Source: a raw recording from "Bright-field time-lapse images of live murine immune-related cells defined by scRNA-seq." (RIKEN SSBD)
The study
The depositors filmed single live mouse cells in bright field, then isolated each with an automated cell picker and profiled it by single-cell RNA sequencing, which gave its type. One set covers three cell lines (T cell, leukemia, hematopoietic progenitor), apparently imaged as a mixture (inferred from the file name); the other covers primary blood CD4+ T, CD8+ T and B cells.

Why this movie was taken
It is one of many recordings in a collection pairing label-free movies with sequencing-defined cell types; it was not chosen for any event and may be uneventful. This cell was assigned to the leukemia line. Greyscale transmitted light, Nikon Ti2-E, 20x objective, one focal plane; brightness is optical contrast and depends on focus, not a reporter. 30 frames, 1 min apart, 0 to 29 min. The field is 32 x 32 µm, enlarged 4x (0.08 µm per pixel as shown), with fixed contrast and no frames dropped or averaged. The crop appears re-centred on the cell in each frame (inferred), so travel cannot be read and surroundings may shift. No treatment, stimulus or control is recorded; medium, temperature and substrate are unknown.

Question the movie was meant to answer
What do the shape, outline and internal texture of this cell look like over 29 min, and do they change?

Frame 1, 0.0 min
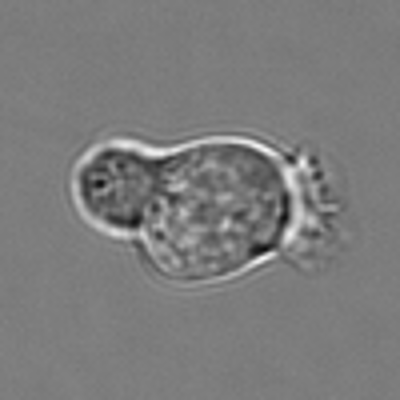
This is a single mouse leukemia-line cell, a blood cell normally able to live without firm attachment. Its shape is set by the actomyosin cortex beneath the membrane, pushing against a large nucleus and the pressure of the cytoplasm. In other leukocytes, actin polymerisation or pressure-driven blebbing extends the front, while myosin II contraction shapes the rear into a uropod (PMC7073024), from which retraction fibres may trail. The recording asks how much this unlabelled cell reshapes itself in 29 min before its RNA is sequenced. Contrast comes from refraction, so no molecule is seen directly.

The cell is already strongly polarised, about 17 µm long excluding its fringe. An 11 µm body, granular and probably holding the nucleus, narrows at a neck into a smooth, rounded lobe about 6 µm across containing a few dark granules. The opposite end carries a tuft of fine, frayed projections. A continuous, sharp outline suggests an intact membrane.

The lobe is probably a contracted uropod and the tuft a ruffling, actin-rich front. Other cells recorded from this line carry a similar dense knob opposite a frayed end, and in other leukemic B cells endocytic vesicles gather in the uropod (PMC9763939), which could account for the granules. The reverse polarity, or a small cell stuck to the body, remains possible, and a dying, blebbing cell is less likely but not excluded. One frame cannot show direction.

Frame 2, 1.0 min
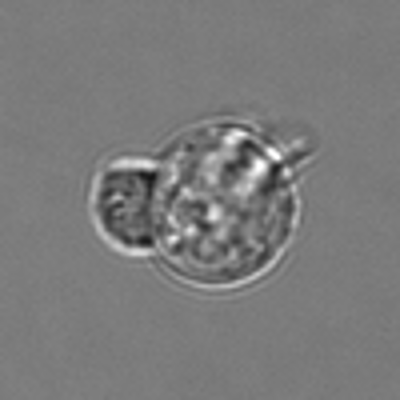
The cell body has rounded up within one minute, from about 12 to 14 µm across its short axis, while the lobe persists. The tapered neck has become an abrupt notch. Cortical tension redistributing cytoplasm could do this so fast, as could the body tilting or settling flatter; one focal plane cannot separate these, and the larger outline does not establish swelling. Inside the body, the texture is coarser, with strong contrast near the tuft, which fits displaced organelles or folded membrane but may partly be a focal shift.

The broad tuft is now a narrow bundle of projections, emerging from a position shifted around the body. They have probably been gathered, retracted or rotated partly out of view.

The lobe keeps its width but projects less, about 5 µm. The body's curved edge now runs across its base, so the body may overlap it. A persistent lobe argues against a short-lived bleb. A constricted uropod partly covered by the rounded body fits best, since other cells of this line carry a similar knob with a sharp base; an attached smaller cell is possible but less likely.

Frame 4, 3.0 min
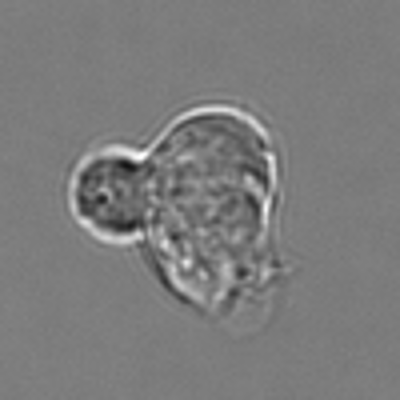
The cell keeps rebuilding its body while the lobe holds its shape, which fits a dynamic actin-rich end opposite a stable, contracted one. At 2 min the body fanned out from the lobe to a frayed margin with a thin spike at its other corner. By 3 min one flank has rounded into a smooth bulge, while the opposite flank tapers to a point with fine projections and a faint, thin veil. The body now measures about 16 by 10 µm, longest across the lobe's axis.

Such turnover suggests ruffles or thin sheets of polymerising actin, perhaps with blebbing at the smooth bulge. It supports the frayed end as the front, and the lobe, still about 6 µm wide, as a uropod. Rolling about the lobe–body axis could also shift the projections.

At 2 min the lobe tapered smoothly into the body without the boundary seen at 1 min, so that boundary was probably overlap, making an attached second cell less likely.

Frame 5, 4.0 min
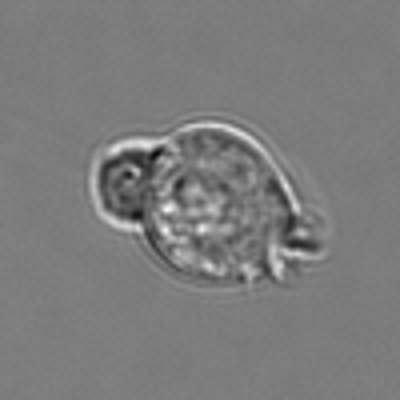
The cell has pulled its body back into a compact, rounder form, about 12 to 13 µm across. The bulging flank has flattened, the opposite pointed flank has filled out, and the projections are now a few short, thick folds or spikes, 2 to 3 µm long, opposite the lobe. Cortical contraction with collapse of thin actin-rich sheets would fit, although rolling could also bring folds edge-on. The bulge lasted too briefly to tell blebbing from a turn of the body.

The lobe is still about 6 µm wide but projects only about 4 µm, and the body's curved edge again crosses its base. That edge returns as the lobe shortens, as overlap from tilting would predict; a tight constriction also fits, and a separate attached cell fits less well. A dark granule, probably the same one, has shifted about 1 µm across the lobe, so its contents move or it turns. The coarser grains in the body may be displaced organelles or a focal change.

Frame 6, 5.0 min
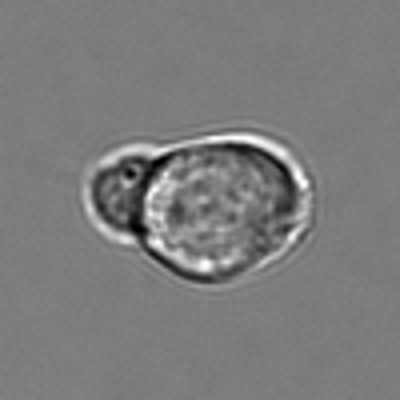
The cell has lost its distinct projections and now has an almost smooth, oval body, about 13 by 11 µm. Only a slight puckering remains at the end opposite the lobe, where folds stood out 2 to 3 µm a minute ago. This continues the pull-back seen at 4 min: actin in the folds has probably disassembled while cortical tension drew the membrane in. The folds could also have rolled above or below the focal plane, so the loss of a front is not established.

The body's interior looks finer and more even, edged on the lobe side and one flank by a bright band beneath a dark rim. A thicker, rounder body bends light this way, and another cell of this line shows the same band as it compacts, so the band is probably optical and supports rounding more than a new arrangement of organelles.

The lobe persists, about 6 µm wide and 4 µm long, with an even sharper boundary at its base. The rounded body overlapping a constricted uropod fits best, though a separate attached cell is not excluded. The dark granule lies closer to one side of the lobe, consistent with continued internal movement or turning.

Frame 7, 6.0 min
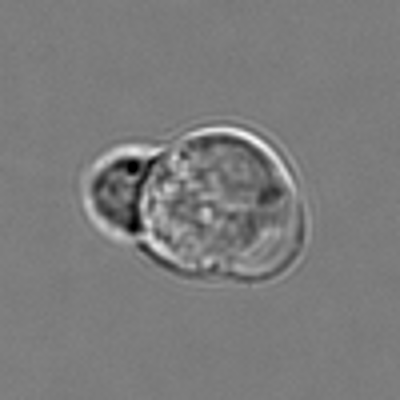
The cell is pushing out again at the end opposite the lobe, this time as a smooth, rounded bulge. The bulge spans about 8 µm of the margin, beside and over the puckered site. It extends roughly 1 to 1.5 µm past the earlier flank, with a shallow notch at one edge and a step in the outline at the other. Its few granules and faint curved lines parallel to its edge fit a broad bleb: cytoplasm presses membrane away from the cortex, and the lines could be old cortex left behind. A thin actin-rich sheet, or optical fringes from a tilted surface, could look similar. Membrane stored in the folds may have supplied it. The pull-back was therefore brief, and repeated activity here strengthens this end as the probable front.

Bright grains now gather in the lobe-side half, perhaps displaced by an off-centre nucleus. The lobe is unchanged in size; its granule looks darker but has barely moved, probably a focal difference.

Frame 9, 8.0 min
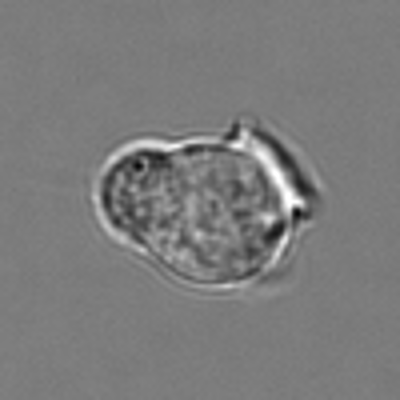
The cell has relaxed the constriction behind its lobe while rebuilding the opposite end. By 7 min the smooth bulge had gone, leaving a flatter margin with crumpled projections and a faint veil at its former site. Loss within a minute fits a bleb pulled back by newly assembled cortical actomyosin, although a collapsing thin sheet remains possible. By 8 min the cell carries a straight, thick ridge about 8 µm long on the neighbouring flank, with a short spike at each end. It is probably an actin-rich ruffle or folded sheet seen nearly edge-on; rolling could also have brought it into view.

The lobe's basal boundary softened at 7 min and is now gone: grainy cytoplasm runs through a broad, shallow neck, and the lobe is wider, about 7 µm. Its dark granule remains inside. This favours one continuous cell over an attached one, with cytoplasm probably flowing into the lobe as neck tension falls, though tilting could also hide a boundary.

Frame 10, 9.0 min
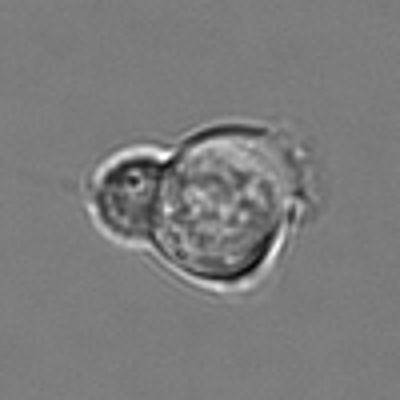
The cell has tightened its neck again, reversing the relaxation of a minute ago. The broad neck has narrowed to about 6 µm, with a sharp notch on one side, and the lobe is back to about 6 µm wide and 5 µm long. Renewed actomyosin contraction at the neck could do this and push cytoplasm back into the body. Tilting could also restore the narrow outline and the curved line across the lobe's base. A faint thread can now be made out beyond the lobe's tip; it may be a retraction fibre, as expected behind a uropod.

The body is rounder, about 11 by 12 µm, and one flank has swollen outward by roughly 1 µm. The thick ridge beside it has gone, leaving a faint, ragged margin with small projections. The ruffle has probably unfolded into a thin sheet or partly collapsed, though rolling could turn it out of view. The lobe keeps its dark granule while the opposite end is remodelled once more, which still fits a stable rear and an active front.

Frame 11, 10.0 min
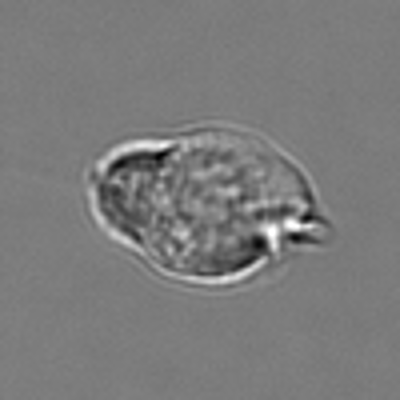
The cell has opened its neck again and spread at the end opposite the lobe, lengthening from about 15 to 17–18 µm without its projections. The neck has widened from about 6 to 8–9 µm and the curved line across the lobe's base is gone. Coarse grains now continue into the lobe, whose dark granule can no longer be picked out. Lower tension at the neck would let cytoplasm and organelles mix between the two, or the granule may simply have left focus. This third opening favours one continuous cell, though tilting could still hide an attached one.

Beside the former ragged margin, the body has filled out a smooth, granule-poor zone with a faint edge. This could be a thin actin-rich lamella that excludes organelles, or a broad bleb. The projections are now a short, thick bundle at one corner with a deep fold beside it, probably membrane gathered as the neighbouring margin advanced; rolling could contribute.

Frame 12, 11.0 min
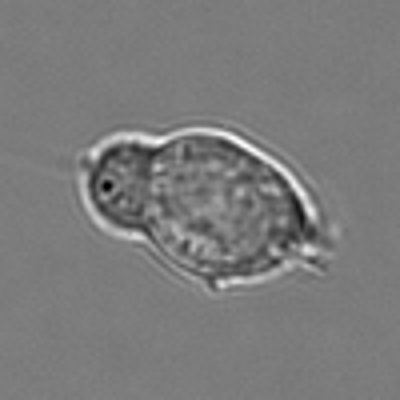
The cell has tightened its neck again and pulled in the smooth margin it spread a minute ago. The neck narrows from 8–9 to about 7 µm, with notches on both sides, and a rounded lobe reappears. Overall length barely changes, so this looks more like local contraction, probably by actomyosin, than whole-cell rounding, though rolling could contribute. The dark granule is sharp again near the lobe's tip, so at 10 min it had probably left focus or been obscured rather than moved into the body.

The granule-poor zone has become a steep, tapering flank, as expected if a thin lamella or bleb retracted. The thick bundle beside it has splayed into finer projections, and a small spur now marks the other flank. A finer-textured central area ringed by grains may be the nucleus.

A faint thread seems to run outward from a nub at the lobe's tip in both frames. If real, it could be a retraction fibre, supporting the lobe as the rear.

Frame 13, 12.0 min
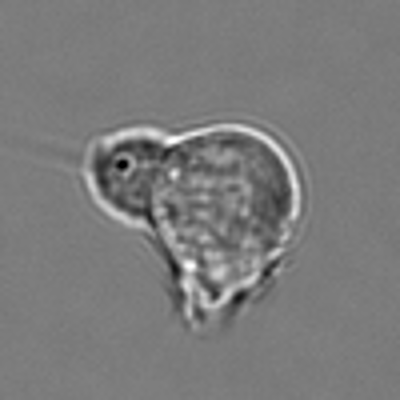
The cell has redirected its active, projecting end to one side, so it now tapers almost at right angles to the lobe instead of opposite it. The spur seen there a minute ago has given way to a pointed corner with projections 2 to 3 µm long, while the earlier splayed bundle is reduced to a ragged stretch of margin. New actin assembly at the spur with disassembly at the old site could do this; so could the whole body swinging or rolling about the neck.

The far flank has rounded out smoothly over a granule-poor crescent about 3 µm wide, perhaps a broad bleb or displaced nucleus.

The neck has tightened to about 6 µm and the body's edge again crosses the lobe's base, so overlap is likely and an attached cell is not fully excluded. The lobe's dark granule lies farther from its tip. The faint thread beyond that tip persists and is clearer. Its double edge is best explained by one thread out of focus rather than two, and a continuous thread ending at the lobe supports, without proving, a tethered rear.

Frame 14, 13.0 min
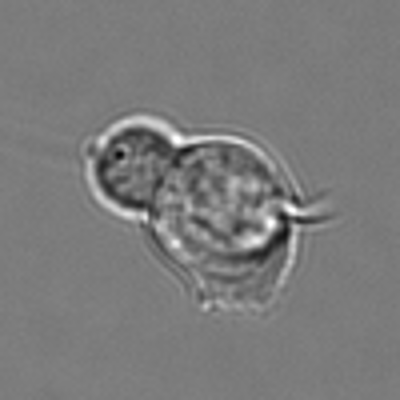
The cell has spread a thin, organelle-free sheet from its redirected end, the clearest lamella-like structure so far. Where the body tapered to a pointed corner a minute ago, a veil about 7 µm wide now extends roughly 4 µm past a steep edge of granular cytoplasm. Its weak contrast and uneven, beaded margin fit a branched-actin lamella better than a smooth, pressure-driven bleb. The curved lines within it may be ruffles, though they could be optical fringes from the step in thickness. A forked spike about 3 µm long marks the corner between veil and far flank, probably a fold or bundled ruffle.

The granule-poor crescent on that flank has gone and the outline has flattened. Its membrane and cytoplasm may have fed the sheet, or the body may have rolled, turning an existing veil into view.

The lobe is rounder, with its neck little changed, its granule still near the tip and a partial line across its base, so an attached cell is not excluded. A nub and faint thread persist at the tip, consistent with a tethered rear.

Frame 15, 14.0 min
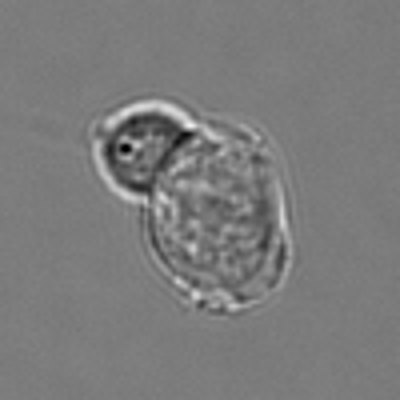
The cell has moved its granular cytoplasm into the sheet it spread a minute ago, so the body is now a broad oval about 14 by 11 µm, long in the sheet's direction. The outer margin held or advanced slightly relative to the neck, while the granular edge moved about 3 µm, leaving a clear rim only 1 to 2 µm wide. This fits a lamella that was filled rather than withdrawn, perhaps by pressure-driven flow and contraction behind it. The body's weaker edge contrast and finer texture suggest it has flattened, though rolling or a focal shift could contribute.

The forked spike has gone, and a faint, thin margin now edges the flank beside the lobe, possibly a new ruffle.

The lobe stays compact and strongly refractile, with its granule near the tip and the faint thread still present. A sharp, almost complete line now separates it from the body. A contracted uropod overlapped by the spreading body explains this best, because the same line has come and gone as the neck changed and other cells of this line carry such a knob; an attached smaller cell is less likely.

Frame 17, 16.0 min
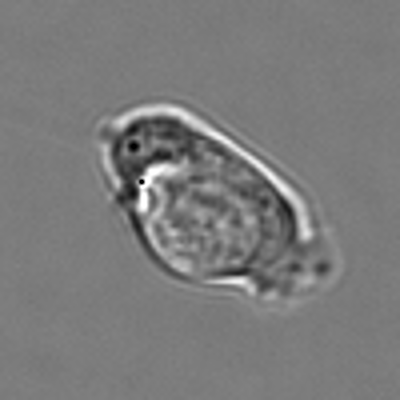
The cell has swung its active end back opposite the lobe and stretched along that axis. By 15 min the side-facing rim had pulled in, so the lamella filled at 14 min did not become a lasting front; the flank facing away from the lobe bulged and bore a small tuft. By 16 min the body tapers there into a faint, ragged veil about 8 µm wide and 4 µm long, bringing total length to about 22 µm. Its low contrast, irregular edge and dark spots fit a ruffling, actin-rich sheet, though rolling may have turned it into view.

One flank now runs smoothly from lobe to body without a notch, favouring a single cell. On the other side, an intense bright crescent could be a membrane cleft or a briefly tilted, overlapping surface that concentrates light; it exceeds the display range, so its depth cannot be judged, and the black point within it is probably a clipping artefact. A smooth-edged, granular area about 9 µm across beside the crescent may be the nucleus. The lobe keeps its granule and faint outer thread, consistent with a lasting, tethered rear.

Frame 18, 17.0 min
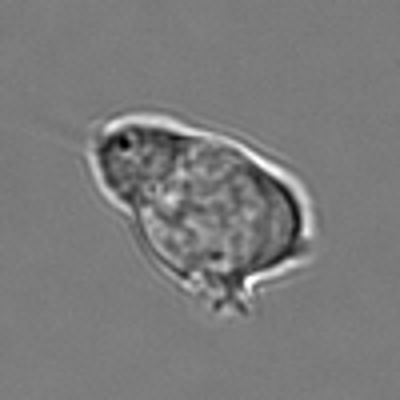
The cell has pulled in the veil it spread opposite the lobe and again shifted its projecting site to one flank, shortening from about 22 to 18 µm. The far end is now smooth and rounded, with only a small nub at one corner. A knot of forked projections 2 to 3 µm long sits on the neighbouring flank. Actin disassembly and contraction could have gathered the veil into these folds, though rolling could have carried it there. A granule-poor crescent 2 to 3 µm wide inside the rounded end may be a broad bleb or cytoplasm beside the nucleus.

The intense crescent at the lobe's base has vanished within a minute, as expected of a passing tilt or shallow fold, and grains now run through a neck about 7 µm wide. The open neck again favours one cell. The lobe keeps its granule near the tip and the faint outer thread, so this end remains the more stable one, probably a tethered rear.

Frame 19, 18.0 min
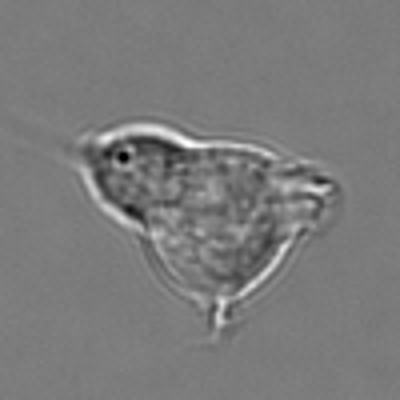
The cell has opened a second active site, rebuilding a folded sheet opposite the lobe while keeping its flank projection. In place of the smooth, rounded end, a pale, streaked extension about 5 µm long now brings the cell to about 21 µm. Its lengthwise folds and faint outer rim fit an actin-rich ruffle better than a smooth bleb. The granule-poor crescent has gone, and its membrane and cytoplasm may have supplied the sheet. Because the flank site stays put, rolling a single tuft around the body cannot easily explain both, though rolling could still have exposed the new one.

The flank's forked knot has become one stalk about 3 µm long with a faint, splayed foot, perhaps a bundled fold or a retraction fibre.

The neck has widened to about 8 µm and grains run through it without a dividing line, again favouring one cell. The lobe now tapers into a clearer nub that runs into the outer thread, its granule still beside it. A taper drawn out toward the thread strengthens the case for a tethered rear, probably pulled taut as the opposite end extends.

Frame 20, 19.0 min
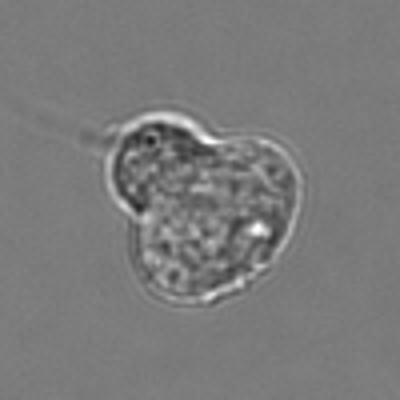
The cell has pulled in both active sites at once, shortening from about 21 to 16 µm and replacing the folded sheet and flank stalk with smooth, rounded bulges. Loss at two separate places points to cell-wide actin disassembly and cortical contraction more than to one tuft rolling out of view, though rolling could still hide some folds. Only a flattened, beaded stretch of margin about 5 µm long remains between the bulges, probably crumpled membrane. A bright spot with curved dark lines just inside it may be an infolded pocket or a refractile granule.

The body's coarser texture, with a few dark-centred rings, fits vesicles crowded into a thicker, rounder cell, but a focal shift could contribute.

The lobe has lost its taper and rounded up, as expected if pull from the opposite end eased, while the faint outer thread persists and the granule stays near the tip. Grains run without a dividing line through a neck still about 8 µm wide, again favouring one cell.

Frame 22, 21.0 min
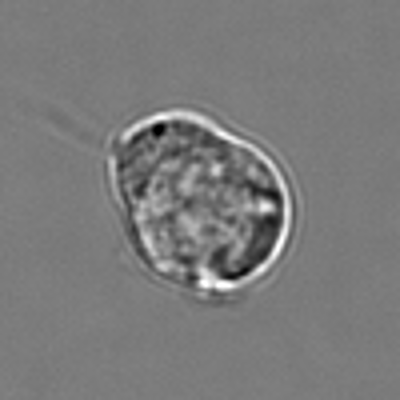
The cell has let its lobe merge into the body while pushing out a broad, smooth bulge at the opposite end. By 20 min the notches beside the neck had nearly vanished, and the crumpled margin had become a straight, thick fold with a faint veil outside it. By 21 min a rounded, granule-poor crescent about 3 µm deep occupies that site, bounded by bright spots roughly 7 µm apart. This sequence fits a short-lived ruffle followed by a bleb, with the spots and dark inner lines marking folded membrane or old cortex at its base. A filled lamella or rolling remains possible.

The neck has opened from about 8 to 10 µm while length stays near 16 µm, so relaxed neck contraction probably let cytoplasm redistribute. This is the strongest evidence yet for one cell. The dark granule and the faint outer thread still mark that end, so a tethered rear could outlast the constriction.

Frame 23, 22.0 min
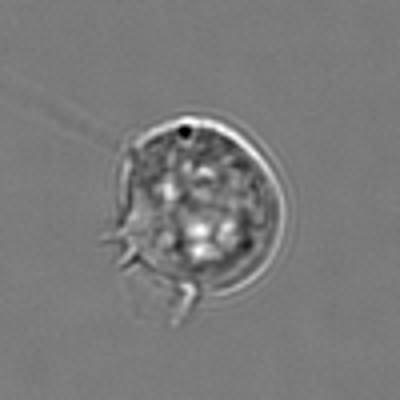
The cell has finished absorbing its lobe and rounded to about 13 by 14 µm, while projecting from one flank instead of opposite the thread. Both notches are gone and the outline runs smoothly over the old lobe site, so I now regard the attached-cell reading as unlikely. Cytoplasm probably spread evenly once the neck's contraction eased.

The granule-poor bulge has flattened to faint curved lines near the margin, as expected if a bleb was pulled back by rebuilt cortex. On the neighbouring flank, the cell now bears spikes 2 to 3.5 µm long, with a faint veil between them, probably a folded actin-rich sheet. The dark granule keeps nearly its distance from the thread, which argues against a large roll as the only cause.

Bright, rounded patches 1 to 2 µm across inside could be vesicles, but a focal shift could produce them. The thread looks straighter and reaches about 10 µm or more, so a tether could persist without a lobe.

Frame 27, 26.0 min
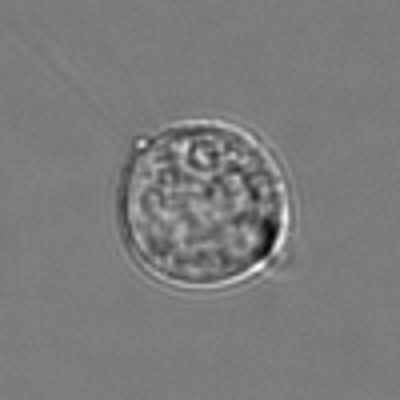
The cell has lost its elongated polarity and rounded into a near-sphere about 13 µm across. At 23 min it gathered its separate spikes into one thick stalk, about 3 µm long, drawn from a taut, straight flank. Within another minute that stalk was gone, leaving a faint veil, probably through actin disassembly and cortical contraction. Small tufts then appeared on one flank and next on the other, so actin remodelling is probably reduced rather than stopped. The seen area has fallen from about 170 µm² while polarised to about 147 µm², as expected when a flattened cell rounds up, so there is no sign of swelling. Mitotic rounding is possible but unsupported, since chromosomes cannot be made out in this contrast. The intact outline without widespread blebs gives no clear sign of death.

The tether probably persists: the faint thread still reaches the cell, near a small nub and now a bright bead, although it has swung by roughly 20° since 22 min. A thread anchored outside would swing like this if the cell moved or turned. The granule near it turned bright, then ring-like, about 2 µm across. A vesicle or lipid droplet shifting in focus would fit better than a change in its contents; vacuole growth is less certain.

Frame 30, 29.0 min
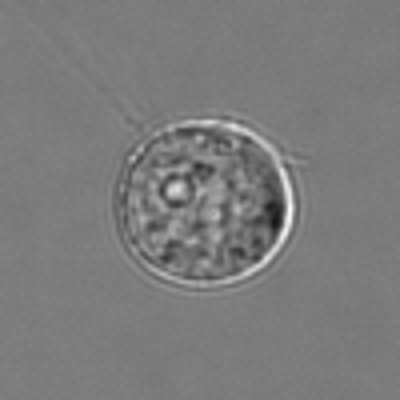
The cell stays rounded, about 13 µm across, and seems to have settled into evenly distributed cortical tension, with only small, short-lived surface activity. A small tuft on one flank at 27 min is gone by 28 min. The cell then has an angular, flattened stretch of margin on the opposite flank, which smooths by 29 min, leaving a thin spike about 2 µm long beside it. This fits weak, scattered actin assembly that no longer organises a front. The steady diameter and intact outline show no swelling or rupture, and no chromosomes can be made out to support mitosis.

The ring-like granule moves nearly 3.5 µm, mostly around the cell and only about 1 µm inward, and now has a bright centre. It turns about 60° about the cell's centre, while the marginal bead turns only 10–15° and the dense peripheral patch shifts one way and then part of the way back. The cell cannot have turned rigidly in the plane by that much, so organelle transport or a roll in depth must contribute. Its link to the earlier lobe granule is uncertain.

The thread still reaches the cell, but the bead, now faint, lies 2–3 µm from its base. A tether remains plausible. Over 29 minutes, the cell went from polarised and ruffling to nearly spherical, cause unknown.

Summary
This mouse leukemia-line cell is shaped by cortical tension, cytoplasmic pressure and probably actin-rich protrusion; no molecule was labelled. From 0 to 19 min it kept a compact lobe, probably a uropod, at one end while ruffles, veils and smooth, bleb-like bulges came and went elsewhere, often within a minute. It bulged opposite the lobe at 6 min, pointed sideways at 12 min, spread a veil at 13 min, and projected at two sites at 18 min, reaching about 21 µm. The neck narrowed and opened repeatedly, as varying actomyosin contraction would predict. The lobe merged with the body by 21–22 min, making an attached second cell unlikely; two other cells of this line carry similar knobs. The cell was nearly spherical by 25–26 min and stayed about 13 µm across to 29 min, with only small tufts and a spike. Its seen area fell by about 15%, so it rounded without swelling. Its outline stayed intact, without clear signs of death or division. The cause of rounding is unknown, and rolling may explain some changes.

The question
The movie answers the question clearly for outline and partly for internal texture. The outline changes from a polarised body with a lobe and frayed projections (0 min), through changing bulges and folds (6, 12 and 18 min), to a near-sphere (29 min). Lobe merging is best shown at 19–22 min and the rounded state at 25–29 min. The interior remains granular, with clear crescents that come and go and a conspicuous granule that is dark until late, then ring-like. Thickness, focus and rolling affect this texture in a single plane, so organelle changes are uncertain. One cell cannot show what is typical of the line, but three others stayed polarised or irregular, rounding only briefly, so the sustained rounding is unusual among these four.

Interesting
1. The cell lost polarity after about 20 minutes of reshaping. It may switch between active and resting states, or handling, cooling or early mitosis may have rounded it. The shape change is certain; its cause is not. Longer, temperature-controlled filming with actin, DNA and viability markers would test this.

2. The lobe opened and tightened its neck repeatedly (for example, 8–11 min) before merging. Pulsed myosin II contraction of a uropod is plausible, with moderate confidence because tilting can mimic it. Rho–ROCK–myosin signalling forms the uropod in other leukocytes (PMC7073024). Z-stacks with labelled myosin, and ROCK or myosin inhibitors, would distinguish these.

3. A faint thread lay beyond the lobe from about 9 min and still met the rounded cell at 29 min, having swung by about 20° as the cell rounded. It stayed joined to the former lobe end throughout, and another cell of this line trails similar threads, so a retraction fibre is likelier than debris; my confidence is moderate. Membrane and actin labels, adhesion-blocking coatings or gentle flow would test attachment. Tracking the nearby granule in three dimensions would measure rolling.

